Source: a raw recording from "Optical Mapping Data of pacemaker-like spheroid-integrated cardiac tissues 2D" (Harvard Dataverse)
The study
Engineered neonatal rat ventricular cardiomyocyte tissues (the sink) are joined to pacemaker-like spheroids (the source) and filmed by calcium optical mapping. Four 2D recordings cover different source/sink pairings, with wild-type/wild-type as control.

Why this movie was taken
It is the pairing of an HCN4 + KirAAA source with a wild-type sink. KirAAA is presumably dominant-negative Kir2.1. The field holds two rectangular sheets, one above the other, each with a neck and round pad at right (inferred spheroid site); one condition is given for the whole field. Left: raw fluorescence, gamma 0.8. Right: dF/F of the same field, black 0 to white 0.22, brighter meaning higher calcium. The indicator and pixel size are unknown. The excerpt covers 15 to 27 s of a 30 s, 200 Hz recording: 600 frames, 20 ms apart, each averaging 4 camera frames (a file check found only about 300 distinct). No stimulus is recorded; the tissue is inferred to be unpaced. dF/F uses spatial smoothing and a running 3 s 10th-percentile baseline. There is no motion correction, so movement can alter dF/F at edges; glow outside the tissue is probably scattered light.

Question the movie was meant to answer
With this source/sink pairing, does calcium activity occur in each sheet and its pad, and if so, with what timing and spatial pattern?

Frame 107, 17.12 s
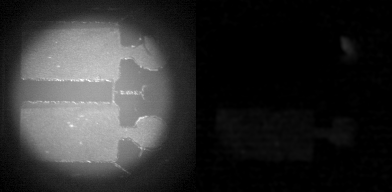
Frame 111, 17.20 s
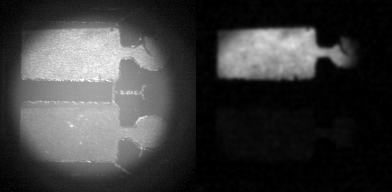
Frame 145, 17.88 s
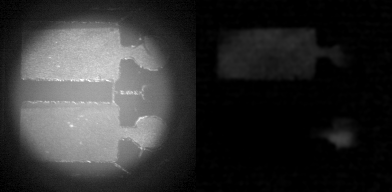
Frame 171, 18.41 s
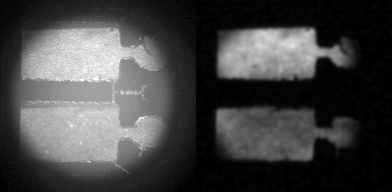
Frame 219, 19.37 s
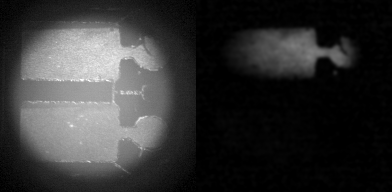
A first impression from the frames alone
The upper source roughly doubles its rate in shrinking steps and then holds a plateau, while its sister tissue keeps its old rhythm. Seen: upper cycles shorten from about 1.34 s through 1.2, 1.0, 0.9, 0.8, 0.75 and 0.70 s to about 0.67 s, then stay at 0.67-0.69 s. The lower source stays at 1.9-2.0 s. Inference: the decaying upper signal at 15.00 s resembles the one at 16.36 s, about 0.55 s after a beat. The beat before the excerpt was therefore near 14.4 s, and the preceding interval was already about 1.35 s. If so, the source left one fairly stable rate and settled at another, rather than drifting. A warming-up pacemaker, a calcium-driven oscillator (store release plus Na/Ca exchange) or a triggered rhythm could do this. Gradual shortening with no extra pad beats argues against relief of 2:1 exit block, and fully quiet diastoles argue against re-entry in the visible tissue. The background does not explain why one of two tissues under the same listed condition does this. Recording or illumination history could contribute, but would have to act on one tissue only.

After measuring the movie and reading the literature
One engineered pacemaker doubles its pace unprompted
In one of two sister heart-muscle tissues filmed together, the beat sped up smoothly from about 45 to 90 a minute with no recorded stimulus while its neighbour stayed slow, and at top speed two lobes of its pacemaker pad, previously out of step, fired almost together.

This is one tissue: 1 of 2 in the movie, 1 of 4 with at least six beats in the dataset. The decisive tests (the full 30 s, drugs, voltage, repeats) could not be run.

The upper tissue really accelerates. Its interval falls from 1.33 to 0.67 s, and its sheet follows 14 of 14 beats, while the sister tissue stays at 1.90-2.04 s. The raw fluorescence shows it directly, so the dF/F calculation did not create it; all 600 frames are unique, and 20 ms averaging is far finer than the effect. The 12 s excerpt, however, does limit what can be said about a start and an end.

Three parts of the first reading change. The plateau is a shallow minimum: intervals rise again to 0.696 s, though by only 4% over five intervals. The slow state was probably not stable: the preceding interval was nearer 1.5 s than 1.35 s. A two-level switch remains possible at about 15%. And the silent diastoles are made by the running baseline: raw diastolic level in the sheet rises 20% and peaks about 5%, so fading dF/F is not fading calcium. Overlap of slow-beat transients accounts for roughly two thirds.

The pad has two lobes split by a cleft. On the first seven beats the upper lobe fires 21-31 ms before the lower. From beat 8, as intervals reach about 0.70 s, this lag collapses to within a few milliseconds, and 4-8 ms returns on the last two beats. The collapse survives every analysis tried; whether the lower lobe truly takes the lead does not, since the 3-5 ms reversal on beats 9-12 depends on outline. In the two steady HCN4 tissues within-pad delay varies by under 1 ms SD. Because the lag persists through most of the acceleration, a takeover is unlikely to be its main cause. Conduction across the sheet also slows, from 20 to 41 ms.

Every beat radiates from the pad without extra pad beats, against exit block and sheet re-entry. The best account is seconds-scale modulation of a focal pacemaker. Calcium loading could drive it or follow it; early diastolic changes are small, and no pre-beat ramp is seen.

Nothing ties it to HCN4+KirAAA: the pairing was filmed once, its sister did not do it, and a wild-type tissue shortened from 3.48 to 2.32 s over four beats. The record is silent and no paper was found. PMC4452796 already describes faster bursts and changing activation sites in neonatal rat monolayers. What is new is a clean, beat-resolved example.

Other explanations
1. Two rates with a switch (first reader): about 15%. For: sigmoidal curve, late lengthening only 4%. Against: earlier interval about 1.47 s, late lengthening. Decided only by the full recording.

2. Relief of 2:1 exit block: <3%. Against: smooth sequence, no extra pad beats.

3. Re-entry: <5% in visible tissue. Hidden micro-re-entry in the spheroid is not excluded.

4. Takeover by a faster second focus as the whole cause: about 10%. Against: the original lobe leads until intervals are 0.70-0.75 s. It could set the minimum. Alternatively one hidden focus changed its exit path; surface calcium cannot separate these.

5. Diastolic rise is only incomplete relaxation: about two thirds explained. Linear summation predicts 160 against 168 observed (sheet) and 138 against 143 (pad); the template tail was extrapolated.

6. Motion, focus, bleaching, frame duplication, averaging: <3% for timing. Shape change could contribute to the raw level: drift at most about 0.15 px in the upper tissue, and texture contrast rises with signal in single beats too.

7. Light, heat, flow or a local mechanical disturbance acting on one tissue: about 10%. Not testable; the pad has a visible dark cleft.

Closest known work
Nearest: PMC4452796 (opened, keyword passages). Neonatal rat cardiomyocyte monolayers mapped for 30 s. Same: beat period varies within a recording, bursts of faster beats, changing activation sites, which the authors suggest may be linked. Left as new: a beat-by-beat smooth doubling in one pad-driven tissue beside a steady sister, with loss of the lag between two lobes of one pad.

PMC6864514 (opened, passages; Sung-Jin Park is an author): TBX18 spheroids driving neonatal rat monolayers. Same: source-sink design, calcium mapping, beating rate and leading site scored. Differs: TBX18; no seconds-scale acceleration in the passages read.

PMC9541716 (opened, passages): murine ventricular cultures, stretch-induced acceleration dissipating after a few seconds. Differs: imposed stretch, electrode arrays.

PMC6337610 (opened, passages): HCN4 biological pacing; no comparable rate change in those passages.

PMC1853135 (Ponard 2007, intrinsic beating variability): could not be opened. PMC5877903, PMC3923067: search results only.

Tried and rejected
Stable-slow-rate reading: calibrated decay matching gives about 1.47 s, not 1.35. Quiet diastole: baseline artefact. Lead-lag of diastolic signal and interval: correlations -0.93 to -0.98 at interval start, -0.97 to -0.99 at its end, trend-dominated, cannot order cause and effect. Coupling between tissues: phases scattered. Lobe timing as noise, threshold, outline or sampling effect: loss of the upper lead survives four thresholds, cross-correlation, steepest slope, three other outlines, pixel bootstrap and halved frame rate; reversal of the lead does not survive every outline. Duplicate frames: 600 of 600 unique, no odd/even step pattern in the signal, so the 'about 300 distinct' note was not reproduced on the decoded frames.

